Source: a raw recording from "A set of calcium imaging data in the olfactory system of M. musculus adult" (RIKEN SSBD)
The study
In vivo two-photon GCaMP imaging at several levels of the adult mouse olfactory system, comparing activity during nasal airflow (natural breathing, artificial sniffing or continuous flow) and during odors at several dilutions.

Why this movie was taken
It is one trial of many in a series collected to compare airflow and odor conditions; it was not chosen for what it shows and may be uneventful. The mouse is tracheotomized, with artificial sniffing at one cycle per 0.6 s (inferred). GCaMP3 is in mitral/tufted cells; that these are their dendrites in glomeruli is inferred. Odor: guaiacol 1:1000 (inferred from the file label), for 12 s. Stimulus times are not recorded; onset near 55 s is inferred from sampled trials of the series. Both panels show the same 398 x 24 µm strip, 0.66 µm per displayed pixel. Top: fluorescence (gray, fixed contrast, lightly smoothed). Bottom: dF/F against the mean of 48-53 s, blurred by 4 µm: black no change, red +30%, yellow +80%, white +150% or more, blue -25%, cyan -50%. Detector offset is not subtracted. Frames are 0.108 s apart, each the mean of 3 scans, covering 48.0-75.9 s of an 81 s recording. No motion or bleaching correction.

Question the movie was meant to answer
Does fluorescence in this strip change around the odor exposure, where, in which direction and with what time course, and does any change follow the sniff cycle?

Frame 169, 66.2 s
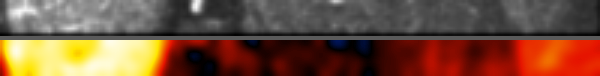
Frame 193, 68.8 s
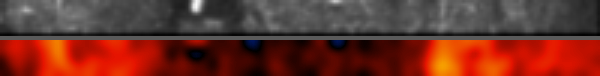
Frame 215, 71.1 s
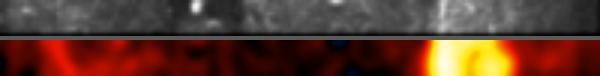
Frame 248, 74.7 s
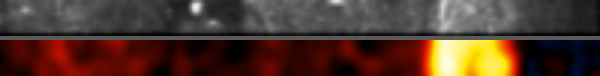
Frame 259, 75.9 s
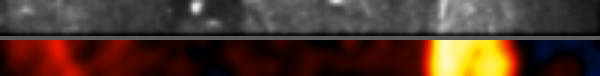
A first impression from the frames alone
An almost silenced glomerulus restarts after the inferred odor end and grows sniff by sniff to a sustained level. Seen: dF/F fades to about 10% by 68.0-68.6 s, jumps at 68.7 s, then pulses with rising crests to about 120% and stays there to the end, near two thirds of the initial peak of about 190%. Airflow moved it by only 1-2% before odor. The onset is abrupt and the later growth spans several sniffs. Known: strong odor can adapt receptor neurons, and very strong drive can push them into depolarisation block. Inference: guaiacol may over-drive a sensitive receptor population, which fires again once concentration falls into its working range. A plain off-response or release from inhibition would more likely be brief, whereas this plateau lasts at least 5 s. If lingering odor drives it, this glomerulus signals weak guaiacol better than strong guaiacol.

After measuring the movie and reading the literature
Glomerulus fades during odor, restarts after it
In one mouse's olfactory bulb, one odor-processing unit went nearly quiet during a 12-second smell and, about a second and a half after the smell seemed to end, switched back on sniff by sniff to a strong response that lasted until the clip stopped, in all four repeats examined; why it does so was not tested.

The cause could not be tested: no dilution series, blank trial, sensory-axon recording or odor trace was available. What follows rests on one glomerulus in one mouse, seen in 4 of 4 trials.

Guaiacol reaches this strip of olfactory bulb at about 55.4 s and excites two glomeruli. The left keeps responding on every sniff. The right peaks at +283%, fades with a time constant near 2.6 s, and is at 13-23% by 67.9-68.6 s. About a second after the left one collapses, the right restarts: 21% to 61% in one frame at 68.74 s, then crests of 71, 121, 154, 162 and 180%, settling near 190%, two thirds of the first peak, to the end of the clip. All four trials restart at the same frame, with crest ratios of 0.64-0.68, and their noise shows they are separate recordings. The restart fills all 24 sub-blocks in each trial, appears in the separately decoded colour panel, and has the spatial pattern of the first response (r = 0.95-0.97). Averaging, display or motion does not explain it. A weak pulse one sniff earlier makes it steep, not all-or-none. The clip stops before the plateau ends.

Leftover odor probably drives the plateau. The right response grows while the left and far-right regions decline, and the left keeps a sniff pulse 8-13 times its pre-odor size. Under airflow alone the right region lags the left by 13-37 ms; in odor it leads by 92-107 ms, and after odor by 133-157 ms, in 4 of 4 trials. This argues against a simple boost of airflow responses, although the small pre-odor pulse may be spill-over. Three earlier comparisons of phase across time windows depended on the assumed sniff frequency and are withdrawn. Against a high-affinity channel, both glomeruli rise together at onset within 20 ms. Depolarisation block of over-driven sensory neurons is my favoured but unproven inference; ordinary adaptation and bulb inhibition remain possible.

The phenomenon is largely known. Conway and colleagues (PMC11633753, opened) report that the mouse glomerulus most sensitive to an ester adapts nearly completely at high concentration, rebounds after odor, and does so because receptor neurons stop transmitting. Their response falls below baseline; this one does not. What remains new, in the passages I read, is another odor under fixed artificial sniffing, regrowth resolved sniff by sniff, and timing relative to a neighbour. The dataset's own paper was not found and may plot these traces. I rate it a highly repeatable new case of a known kind.

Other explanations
1. Ordinary transduction adaptation that recovers while residual odor remains, without spike block (about 0.2, overlapping with over-drive). For: smooth fade and recovery over several sniffs. Against: response grows while the odor proxies fall. Separating test (axon imaging or spike recording): not available.
2. Bulb inhibition with release afterwards (about 0.15). For: the restart follows the left glomerulus's collapse in 4 of 4. Against: a sniff-locked plateau near two thirds of peak for at least 5 s from a glomerulus that airflow hardly moved before; in the published analogue the adaptation was also in sensory axons and survived GABA-B/D2 antagonists. Not tested here.
3. Airflow (mechanosensory) responses boosted after odor (about 0.1). Against: relative to the left glomerulus the right one goes from a 13-37 ms lag before odor to a 133-157 ms lead after, 4 of 4. Caveats: the small pre-odor pulse correlates with the far-right region (r 0.52-0.78) and grows towards it, so it may be spill-over; a changed phase in the left glomerulus would also alter the difference.
4. Valve, flush or flow change at odor end (about 0.05). Blank trials not available; the left glomerulus shows no such jump.
5. Movement, focus, bleaching, repeated frames, averaging or display (<0.02). Against: checks.

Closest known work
Nearest, opened: PMC11633753 (Conway et al., Sci Adv 2024). Same: GCaMP in mouse mitral/tufted glomeruli; the glomerulus most sensitive to the odor adapts nearly completely at high concentration and rebounds after odor (1.35 dF/F, N = 9) with a delay that grows with stimulus strength; the adaptation is also in sensory axons and not abolished by GABA-B/D2 antagonists; a model attributes fade and rebound to depolarising block. Differs: ethyl tiglate and GCaMP6f; the signal falls below baseline. Left as new in the passages I read: guaiacol, GCaMP3, fixed artificial sniffing, sniff-by-sniff regrowth, and the timing relative to a neighbouring glomerulus. Keyword searches for 'linger' gave no passage.
PMC9757753 (Tadres et al. 2022, depolarisation block in olfactory sensory neurons): cited by Conway; could not be opened.
PMC4585128 (habituation reflects reduced peripheral input): not opened, search excerpt only; no rebound in the excerpt.
PMC4672005 (opened by keyword): matches concerned only sniff detection, no rebound passage.
PMC12236928 (opened by keyword): no match.

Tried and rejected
- Withdrawn after a check: phase comparisons between time windows. 'Post-odor pulse within 9 ms of its odor phase' ranges from -50 to +87 ms, 'left pulse 32-67 ms later after odor' from 0 to +131 ms, and 'right pulse 155-171 ms earlier than before odor' from -29 to -237 ms when the assumed sniff frequency varies from 1.655 to 1.670 Hz. Only same-window differences between regions are kept; they change by 4 ms or less.
- Higher affinity shown by earlier onset: not seen (within 20 ms).
- Strictly all-or-none restart: not supported.
- Duplicate trials, repeated frames, drift, clipping, a different structure: rejected.
- Display or colour-map origin: rejected.
- Dilution, blank and axon tests: no such movies offered.

